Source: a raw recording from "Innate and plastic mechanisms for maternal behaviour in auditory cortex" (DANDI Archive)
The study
The authors image calcium in excitatory or inhibitory neurons of the auditory cortex of female mice while playing pure tones, recorded pup distress calls, or calls morphed in tempo. They ask how much of the cortex's sensitivity to pup calls is innate and how experience with pups and oxytocin shape it.

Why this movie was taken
It is one of many recordings from pup-naive and pup-experienced females, made to compare responses across sounds, cell types and experience. This is a virgin female (C57BL/6) co-housed with a mother and litter; left auditory cortex in vivo. A calcium indicator (type not recorded) labels inhibitory neurons; a cell brightens as calcium rises with firing. Pup calls were played; the notes list j1a as non-prototypical but do not classify j8a or j3a. Sound times are not stored, so brightening cannot be tied to a call. One grey panel, about 3.9 frames per s, 58.62 s, cut from raw frames 970-1203 of 1220. A 5-frame running mean (1.3 s) and slight smoothing blur fast events; contrast is fixed. Motion and bleaching are uncorrected; fine flickering grain is photon noise. Scale not recorded; the view may be rotated or mirrored. The clip was not chosen for its content and may be uneventful.

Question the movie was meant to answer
Do inhibitory neurons in an experienced female change their calcium signal while pup calls are played, and if so which cells and how?

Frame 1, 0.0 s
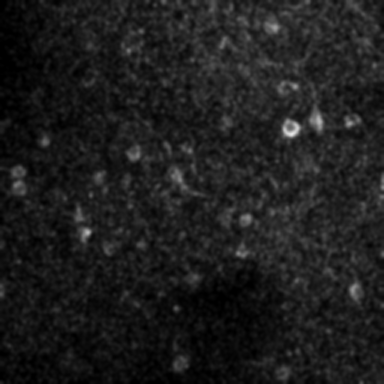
The labelled cells are inhibitory neurons of the auditory cortex, a sparse minority scattered among excitatory neurons that carry no indicator here and so stay unseen. About two dozen somata stand out against a faint haze that probably comes from their dendrites and axons. In cortex generally, such cells receive thalamic and local excitatory input, fire, and release GABA, which sets how strongly and how precisely neighbouring excitatory cells answer a sound. Firing opens voltage-gated calcium channels, so the indicator brightens with spiking, though it decays more slowly than the spikes themselves.

The experiment probes whether these cells change their calcium while pup calls play to a virgin female that has lived with pups.

At this moment most somata are dim, and a few are brighter. The brightest is a ring, because the indicator fills the cytoplasm and is largely excluded from the nucleus. Beside it, a spindle-shaped neuron tapers into a process, and another cell farther off extends a thin dendrite, so several morphologies are present, but shape alone cannot assign a subtype. One frame cannot separate recent firing from high resting calcium or strong expression. The large dark patch is probably the shadow of an overlying blood vessel, which would hide activity there.

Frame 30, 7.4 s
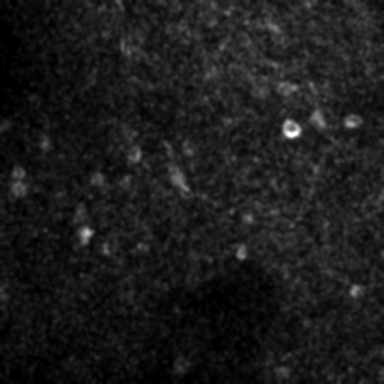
The inhibitory network shows no clear, shared calcium rise over these seven seconds. The brightest ring-shaped neuron stays bright throughout, stepping up by nearly half between 1.0 and 1.5 s and then holding. Calcium from a single burst would probably have decayed noticeably by 7.4 s, so steady firing, high resting calcium or strong expression fits better than one past response.

Its neighbours vary separately. The spindle-shaped neuron drops to less than half its brightness by 1.5 s, just as the ring and the neuron above it brighten, stays dim to about 4 s and then partly returns. The small neuron on the spindle's other side doubles by about 4 s and starts to fade near 7 s. These could be calcium changes in individual cells, but opposite steps at one moment suit a shift in depth, and outlines change too. The spindle becomes a broader triangle, the lower-right neuron looks smaller, and the neuron with the thin dendrite now appears as a longer body. Firing does not reshape cells this way, so different slices of each cell probably came into focus. None of these changes can yet be called a response to pup calls.

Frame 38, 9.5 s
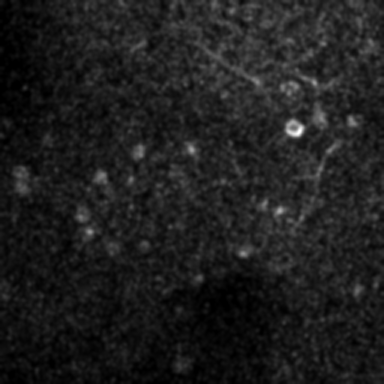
The tissue most likely shifted in depth here, so the imaging plane now cuts through a different part of the inhibitory network. Between 7.7 and 9.2 s the elongated neuron with the thin dendrite dissolves, while long dendrites emerge elsewhere. The triangular neuron's upper process now forks, and a curved dendrite with a side branch appears below it, probably its own. The neuron above the bright ring changes from a patch to a speckled ring, as if now cut through its nucleus. All somata also move sideways together by a small amount, as expected if the brain moved. Averaging could make an abrupt shift look this gradual.

Calcium entering dendrites could brighten them too, but would not erase one soma and reshape others. The small neuron near the vanished cell brightens and the lower-right one fades; either could reflect firing, but neither can be separated from the shift. The bright ring persists, still without a clear transient.

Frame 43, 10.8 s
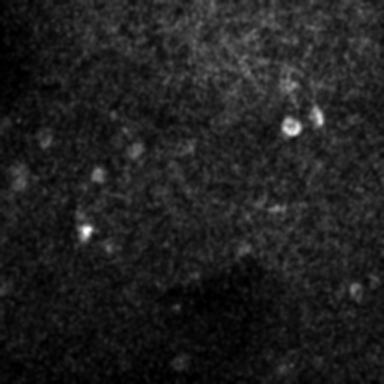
The tissue has most likely shifted depth again, carrying the dendrites exposed a few seconds ago out of the imaging plane. From about 10.0 s the long dendrite, the forked process and the curved branch fade together, while somata move slightly the same way. The small neuron beside the triangular one nearly disappears, and a neuron near the far edge of the field becomes ring-like. Losing calcium would not do all this at once. Averaging can stretch a sudden movement over about this long.

Two neurons brighten strongly: the triangular one, now a compact wedge, and one in the sparse group on the opposite side, which climbs steadily from 10.2 s while the cell just above it fades. Both could be firing, the second more plausibly because it stays in place, but better focus could explain either. A decay without further movement would favour firing.

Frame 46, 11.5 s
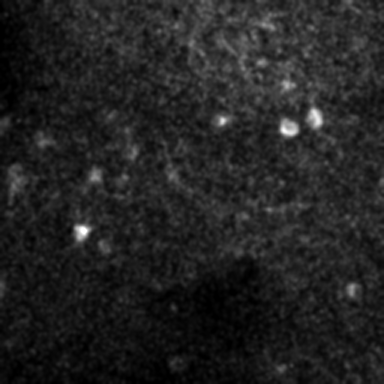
The tissue has most likely moved in depth again, bringing other inhibitory neurons and processes into the plane. A neuron on the side of the bright ring away from the triangular cell appears between 11.0 and 11.3 s and scarcely brightens further by 11.5 s. A sustained calcium rise should keep building through the 1.3 s average, whereas one brief, bright exposure would enter in a single step and hold, so this soma may have crossed the plane only momentarily. A calcium burst remains possible, but a normally slow indicator decay fits that timing less well.

Other changes support movement: the ring's opening narrows and shifts off-centre, another faint soma emerges with a thin process, fine dendrites sharpen, and the cells drift together. The triangular neuron broadens, while the bright cell in the sparse group becomes more triangular without clearly fading. That reshaping weakens my earlier argument that its fixed position favoured firing.

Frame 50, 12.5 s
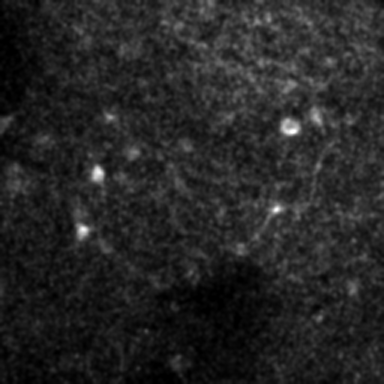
The tissue has most likely moved back toward the depth it held around 9.5 s, returning fine dendrites to the plane. A curved dendrite below the triangular neuron, probably the same one seen then, emerges from 12.0 s. A bright spot with its own process, either a small soma or a dendritic branch point, builds nearby. The triangular neuron fades and narrows meanwhile, and the bright ring's opening becomes clearer.

The neuron that appeared beside the ring near 11.3 s holds until 12.3 s, then vanishes in one step. Five averaged frames is just what a single bright raw frame would leave, which strengthens the brief plane-crossing reading; calcium would normally trail off.

In the sparse group, the lower bright neuron dims by about a third after 12.0 s, while a neuron farther up, not the adjacent cell that faded near 10.8 s, almost doubles. Depth movement could explain both, although the upper neuron may also be firing.

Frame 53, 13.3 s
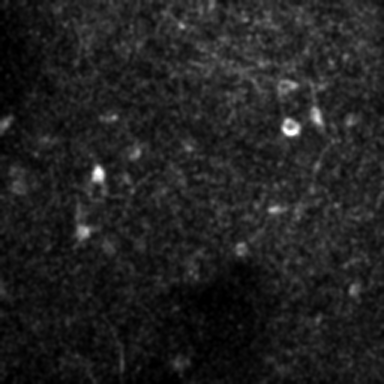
The imaging plane probably settles through a slightly different depth here, cutting several inhibitory neurons more cleanly and giving no clear sign of a shared calcium rise. The neuron above the bright ring resolves from a patch into a hollow triangle, its nucleus now in the plane. The spindle-to-triangular neuron sharpens along with its upper process from 12.8 s. Soma and process brightening together could reflect calcium, but the simultaneous sharpening of its neighbours favours focus. The bright ring stays strong.

The bright spot that built earlier holds until 12.8 s, then flattens and dims as its process fades. That process runs toward a small soma beside the dark patch, which becomes ring-like, so the spot may be a dendritic segment or branch of that cell, though continuity is unproven.

In the sparse group, the lower neuron dims, mostly after 13.1 s, while thin structures appear below the upper one. Calcium decay could contribute to the dimming, but the new structures again point to a depth change.

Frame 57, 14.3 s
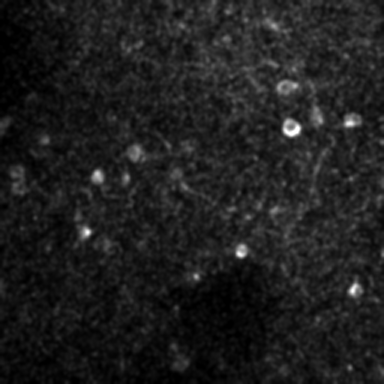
The imaging plane has most likely moved again, though a few inhibitory neurons may also be raising their calcium. The soma beside the dark patch is the best candidate: it keeps its position and nearly its size while more than doubling in brightness from 13.8 to 14.3 s. The lower-right neuron and the small neuron beside the triangular one brighten over much the same time, so shared input is possible. However, the small neuron also widens and the lower-right one gains a tapered tip, as different slices of the cells would show.

Other cells support movement. The triangular neuron fades with its upper process, an elongated soma in the sparse group disappears, and a faint neuron there expands into a full round profile. Nearby, a dim soma emerges with a dendrite apparently leaving it. The group's upper bright neuron shrinks and loses over a third of its brightness steadily from 13.3 to 14.1 s, so calcium decay may add to the change of focus there. Continued brightness without reshaping would strengthen the case for firing beside the dark patch.

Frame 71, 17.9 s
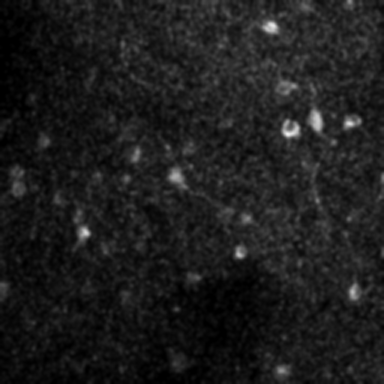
The inhibitory soma beside the dark patch gives the strongest candidate calcium transient so far. It brightens to a peak near 15.4 s, about 3.6 times its level at 13.8 s, holds to about 16.1 s, then loses some 40% by 17.4 s, while staying compact and in place. The lower-right neuron rises with it, peaks near 15.1 s and halves by 17.2 s, also without changing size. A burst of firing followed by calcium clearance and indicator decay would produce both courses. Their onset overlaps the last shift in depth, but during the decline the bright ring, the small neuron and the triangular neuron stay almost constant, so focus explains it poorly. Two separated cells rising together may share input, although without sound times they could be spontaneous or call-evoked.

Between 17.4 and 17.9 s the tissue most likely shifts depth: the triangular neuron fills in abruptly, the neuron above the ring dims, and a soma appears at the far edge. The triangular neuron now sends a short process to a spot from which the curved dendrite previously ran, which supports its being that neuron's dendrite. The soma with a dendrite in the sparse group also brightens, its dendrite now clearly joining it.

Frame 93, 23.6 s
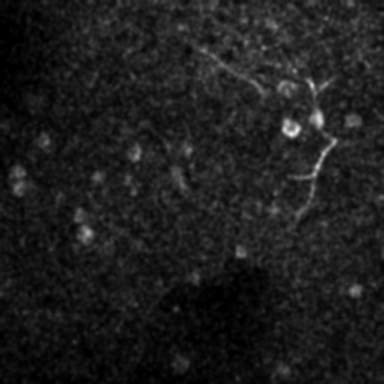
The soma beside the dark patch probably fires again, in the steady interval before another change of depth. It dims by 18.7 s, while the plane is away, and is still low when the bright ring and small neuron have recovered at about 19.2 s. It then doubles to a peak at 20.5 s and falls by about a third by 21.5 s, while the ring and triangular neuron hardly change and the small neuron varies only modestly. A rise that lags the return of focus by about a second fits calcium better than depth, and strengthens the reading of its earlier transient as firing.

Later the tissue is most likely carried through depth, ending near the plane seen around 9.5 s. By 23.6 s the same forked process, curved dendrite with its side branch and separate long dendrite have reappeared, mostly after 22.5 s, while the small neuron beside the triangular one fades to a pale disc and the soma at the far edge nearly vanishes. The triangular neuron's dendrites are now about 1.5 to 2 times as bright as at 9.5 s, while the separate long dendrite gains only a quarter, so calcium may also have risen in this cell. The curved dendrite now appears to join the triangular neuron through a short bent process, which strengthens that assignment.

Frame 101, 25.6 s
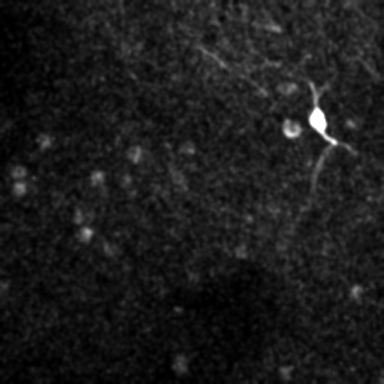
The triangular neuron comes into view as one continuous cell, and it may also be raising its calcium. From 23.6 to 24.6 s its soma brightens by about 70%, and its forked upper process and curved dendrite, already in view, brighten by about 60 to 75%. The bright ring barely changes. However, the separate long dendrite also gains nearly half, the running mean is still absorbing the arrival of this plane, and the small neuron shrinks from a disc to a spot, so much of the change is probably focus. Relative to 9.5 s, when the same processes were in view, this neuron's dendrites are now about three times as bright and the long dendrite less than twice. That difference leaves a modest case for raised calcium.

After 24.8 s, movement in depth clearly contributes. The soma swells into a full spindle, reaching the display limit, and its lower trunk thickens, while the curved dendrite fades, its side branch vanishes and the separate long dendrite breaks up. The plane probably now passes through the middle of the soma and its trunk. That trunk visibly splits into the curved dendrite and a second branch, settling that the curved dendrite belongs to this neuron. Dendrites leave both poles, a bipolar-like form that still does not identify its subtype. Dimming without reshaping would favour a calcium transient.

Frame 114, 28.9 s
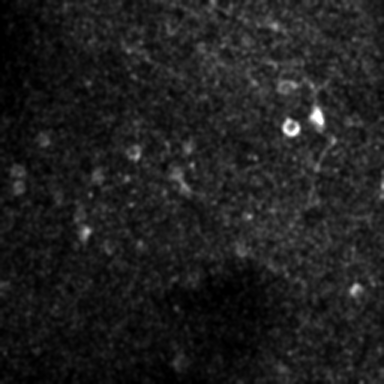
The bipolar-like neuron is most likely drifting out of the imaging plane, so its dimming does not pass the test I set for a calcium transient. Its soma and trunk stay bright to 26.6 s while the curved dendrite sharpens. Around 27.1 s that dendrite, the second lower branch and the separate long dendrite weaken together. The curved and long dendrites then partly return by 28.4 s, suggesting a brief depth excursion. Finally the soma shrinks to a wedge and its trunk disappears, leaving a gap before the still-visible branch point. Calcium decay may contribute, but would not remove one connecting segment this selectively.

Other inhibitory neurons fit a new plane: the bright ring closes from a cup into a full ring, the cell above it becomes more ring-like, and a soma with a short dendrite sharpens mid-field. The lower-right neuron brightens mainly after 27.1 s while staying compact, so firing is possible there, but focus could equally explain it. No shared calcium rise is evident.

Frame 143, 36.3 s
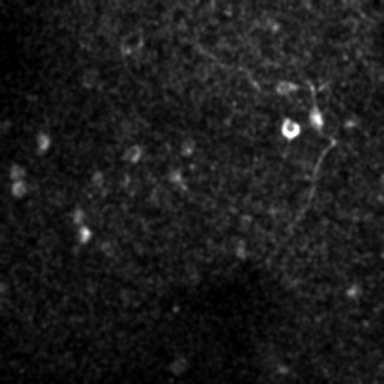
The inhibitory neurons are most likely being carried back and forth in depth. The bipolar-like neuron's curved dendrite nearly disappears at 30.2 s, is strong at 32.8 s, weak at 35.1 s and long and continuous again at 36.3 s. The mid-field neuron's dendrite does roughly the reverse, clear at 30.2 and 35.1 s but almost lost at 32.8 s. Two cells at different places trading visibility fits a moving plane better than alternating calcium.

Two changes do not simply follow this alternation. The soma beside the dark patch brightens by 30.2 s, stays bright to 32.8 s despite the change of plane, then fades, so a calcium rise is somewhat more plausible there, although its final elongated outline shows a new slice. Several sparse-group neurons brighten at 35.1 to 36.3 s while staying in place, perhaps from shared input. However, the upper cell of one pair dims as its lower partner brightens, and a large hollow soma newly appears nearby, so a depth shift could explain both. No network-wide rise is evident.

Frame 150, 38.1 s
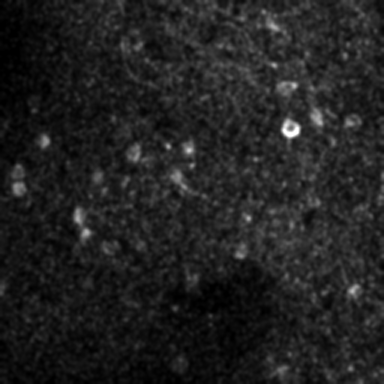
The tissue most likely slips back to another depth, taking the bipolar-like neuron's dendrites out of the plane. Its upper fork and curved dendrite hold to 36.9 s, weaken from 37.4 s and are nearly gone by 38.1 s, and its soma dims. The mid-field neuron's dendrite returns from 37.6 s, repeating their earlier trade, while the small neuron beside the bipolar-like one opens from a spot into a ring. A small dark gap, perhaps a vessel, also appears in the haze below the bright ring around 37.4 s; calcium cannot easily make that.

In the sparse group, the lower partner dims gradually as the upper brightens, from about 36.6 to 38.1 s, which weakens my suggestion of shared input to that pair. A neuron near the group's outer edge, which brightened around 35 s, stays bright through this change of plane, so raised calcium remains possible there. A compact soma above the mid-field neuron brightens in place from 37.4 s, so it may be firing, though focus could explain it. The haze also brightens around the bright ring and toward the lower-right neuron. Calcium in fine processes could contribute, but so could a plane richer in them.

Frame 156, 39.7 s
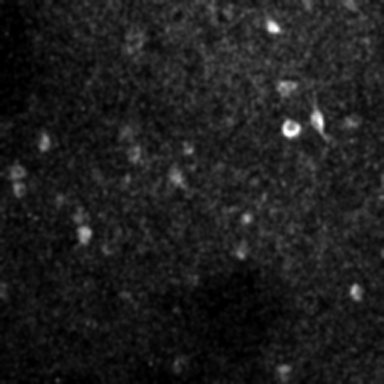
The tissue most likely shifts back in depth, returning the bipolar-like neuron's soma to the plane. Between 38.4 and 38.9 s it turns from a dim patch into a bright spindle with its lower trunk, then holds, its curved dendrite still missing. Over the same time, a neuron beyond the cell above the bright ring condenses from a faint streak into a bright, compact soma. Shared input could raise calcium in both, but reshaping elsewhere favours movement: the bright ring's opening moves off-centre, the small neuron beside the bipolar-like one loses its ring, and the mid-field neuron blurs as its dendrite fades.

In the sparse group's lower pair, the upper cell fades as its partner fills out, another exchange that suits depth movement. The compact soma above the mid-field neuron shrinks and dims, weakening my suggestion that it fired. The brighter haze fades as the dark gap disappears, so it probably reflected the plane rather than calcium.

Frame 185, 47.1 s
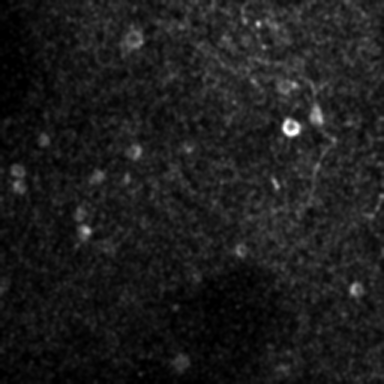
The inhibitory neurons most likely pass through one broad excursion in depth, leaving the bipolar-like neuron's dendritic plane and later coming back near it. Its upper fork and curved dendrite are clear at 41.0 s, weaken from 42.2 s, are nearly lost by 44.5 s and return at 47.1 s. The small neuron beside it and the mid-field neuron do roughly the reverse, being clearer at 43.5 to 44.5 s and nearly gone at 47.1 s. The compact soma beyond the cell above the bright ring collapses into a streak by 41.0 s, confirming that its earlier brightening was mainly focus. The large hollow neuron beyond the sparse group appears as a full ring near 43.5 s, is lost by 45.6 s and is returning at 47.1 s.

The bipolar-like soma is dimmer at 47.1 s than at 41.0 s although its dendrites are again in view, so its calcium may have fallen. However, it is now a wedge separated from the branch point, as at 28.9 s, so the slice differs. The sparse group's outer neuron, bright since about 35 s, fades back to its earlier level by 45.8 s. Its rise outlasted several plane changes, which makes slow calcium change plausible, but the bright ring also declines from about 44 s, so slow drift could contribute. No shared rise across the network appears.

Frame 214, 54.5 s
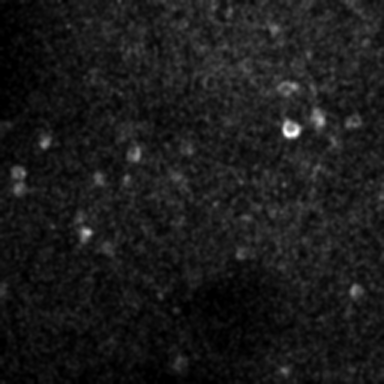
The tissue most likely keeps moving in depth, carrying a large hollow neuron beyond the sparse group out of the plane. Its soma is a strong ring at 48.4 s, a paler disc at 49.7 s and a faint outline with a curved process by 50.7 s. At 52.0 s a curved, branched process remains where the soma has all but gone, and both are lost by 53.2 s. Calcium decay would not replace a soma with its probable dendrites.

The bipolar-like neuron's curved dendrite weakens at 49.7 to 50.7 s, returns at 52.0 s and then breaks up. The soma beside the dark patch dims and recovers with it; these changes are small beside its rises near 15 and 20 s and fit focus. The small neuron beside the bipolar-like one stays visible from 50.7 s, even when that dendrite returns, so their exchange is not strict.

In the sparse group, the lower neuron is brightest and compact near 53 s, possibly firing, but its upper partner fades then. No shared calcium rise appears.

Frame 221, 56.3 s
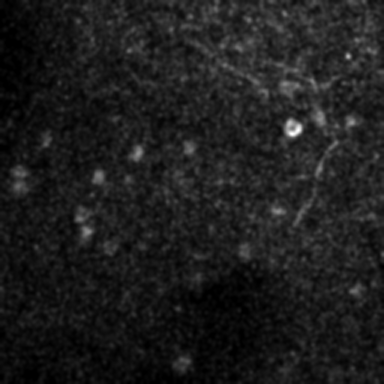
The tissue most likely moves through depth in two stages, ending near the plane that holds the bipolar-like neuron's dendrites. From 55.0 to 55.8 s its soma fades, the bright ring closes from a cup into a full ring, and both the small neuron beside the bipolar-like one and the cell above the ring lose their hollow profiles, so the plane is probably leaving their nuclei. A soma at the far edge also vanishes.

Between 56.1 and 56.3 s the forked upper process, the curved dendrite and the separate long dendrite sharpen together. Because this happens in essentially one step of the running average, a sudden shift explains it well. Dendritic calcium could contribute, but the bipolar-like soma recovers only modestly and stays dimmer than at 54.5 s.

In the sparse group, the upper partner returns by 55.8 s as the lower one dims, repeating their exchange and weakening the case that the lower cell was firing at 53.2 s. No shared calcium rise appears.

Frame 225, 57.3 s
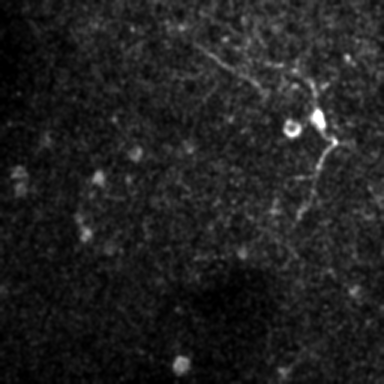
An inhibitory neuron across the dark patch from the bright ring gives the clearest candidate calcium rise of the movie. Until about 56 s its soma stayed dim with the same rounded outline through every change of plane. It now brightens steadily to about four times that level at 57.3 s, with its position and size unchanged. At about 24 s, when the same dendrites were in view, it did not brighten, so focus alone explains this poorly; a burst of firing fits well.

The bipolar-like neuron may be firing too. Its soma brightens slightly by 56.6 s, jumps by 56.8 s and then stays near the display limit, which could hide any further rise. Its branch point and curved dendrite keep brightening to 57.3 s, over several averaged frames, so more than one raw frame contributed. Movement also contributes here: the missing trunk segment reconnects soma to branch point, the separate long dendrite brightens as well, the cell above the bright ring breaks up, and the small neuron beside the bipolar-like one vanishes.

One sparse-group neuron brightens modestly while others dim, so any calcium rise involves a few cells rather than the whole network.

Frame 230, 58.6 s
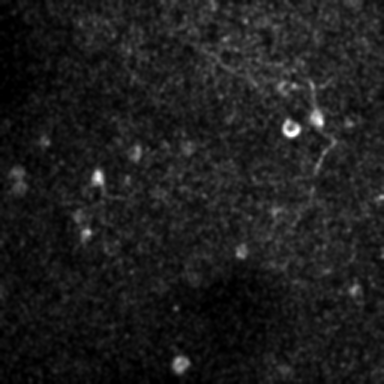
The neuron across the dark patch holds its calcium signal, peaking at 57.6 to 58.1 s at nearly five times its earlier level and declining only slightly by 58.6 s. Its outline stays the same and remains ring-like, while the bipolar-like neuron's dendrites fade, so its brightness does not follow the change of plane. Slow calcium clearance and indicator decay after a burst would look like this, though the clip ends too soon to see a full decline.

The bipolar-like neuron remains ambiguous. Its soma stays near the display limit until 57.9 s, drops most at 58.1 s and keeps falling to 58.6 s, and its branch point fades over the same second, so calcium decay is possible. However, its second lower branch is lost, the separate long dendrite and curved dendrite weaken by similar fractions, and the cell above the bright ring and the small neuron partly return, so the plane is moving too. A sparse-group neuron brightens further from 57.6 s while a thin process appears below it, so either firing or focus could explain it.

Over the clip, depth movement dominates, but a few neurons show changes that it does not readily explain. No shared calcium rise is evident, and no response can be tied to pup calls.

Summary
Inhibitory neurons of the auditory cortex release GABA, which shapes how neighbouring excitatory neurons answer sound. Their firing admits calcium, which brightens the indicator. Here that signal is mixed with depth movement, most likely of the brain, which repeatedly carries cells through the imaging plane.

At 0.0 s about two dozen somata are visible. Dendrites enter at about 9.2 s, leave by 10.8 s and return near 12.5, 23.6, 36.3, 41, 47.1 and 56.3 s, while other somata fade or change profile. The bipolar-like neuron is the clearest case: it is a spindle at 0.0 s, a small patch at 12.5 s, a bright soma with branching dendrites at both poles at 25.6 s, a spindle lacking its curved dendrite at 39.7 s, and a wedge with dendrites at 58.6 s. The bright ring-shaped neuron stays bright throughout. Against this background, a soma beside the dark patch rises and falls twice (peaks near 15.4 and 20.5 s), the lower-right neuron rises with it the first time, and a neuron across the dark patch brightens nearly fivefold after 56.3 s. These cells stay compact and in place. No shared calcium rise appears.

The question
Individual inhibitory neurons do probably change their calcium during this recording, but the movie cannot say whether pup calls cause it. Most brightness changes come with reshaping, vanished somata or newly exposed dendrites, as different slices would show. Three cells are harder to explain by focus. The neuron across the dark patch was dim at every depth for 56 s and then brightened without changing outline. The soma beside the dark patch fell by about 40% from 15.4 to 17.4 s, and the lower-right neuron by half from 15.1 to 17.2 s, while the ring, the small neuron and the bipolar-like neuron stayed steady; the first of these then doubled after focus had already returned near 19.2 s. The bipolar-like neuron (23.6 to 28.9 s and after 56.6 s) is a weaker candidate. Its dendrites near 24 s are about three times as bright as at 9.5 s, but a separate dendrite also gained, and its soma reaches the display limit. Without sound times, even a genuine transient could be spontaneous. The absence of a visible shared rise does not show that other cells ignored the calls, since movement could mask modest responses.

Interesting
1. The imaging plane repeatedly returns to recognisable depths, which suggests recurring brain displacement. I am fairly confident of the movement but not of its cause. In awake mice, axial shifts of several microns occur and can pass for activity [PMC7318612]. Locomotion, grooming or startle could contribute here, and movement itself changes how auditory cortex responds to sound [PMC6751373]. Behavioural video, an inert second fluorophore and rapid volumetric imaging would separate these.

2. The ring-shaped neuron stays bright across planes (0.0 to 58.6 s), and it is also among the brightest cells in another recording of this field from the same mouse. It could fire tonically, hold high resting calcium or express the indicator strongly. The persistence is clear; the cause is unknown, and its dark nucleus gives no sign of a nucleus filled with indicator. Targeted electrical recording, or calibration against a calcium-independent marker, would help.

3. The bipolar-like neuron has a forked upper process and a lower trunk that splits (25.6 s). Bipolar shapes dominate among rodent calretinin interneurons, some of which express VIP [PMC4067953], and VIP cells can inhibit other inhibitory cells [PMC5167764], but one optical plane makes any assignment only a guess. A depth stack for its full arbor, followed by staining of the same cell for VIP, calretinin, somatostatin and parvalbumin, would test it.

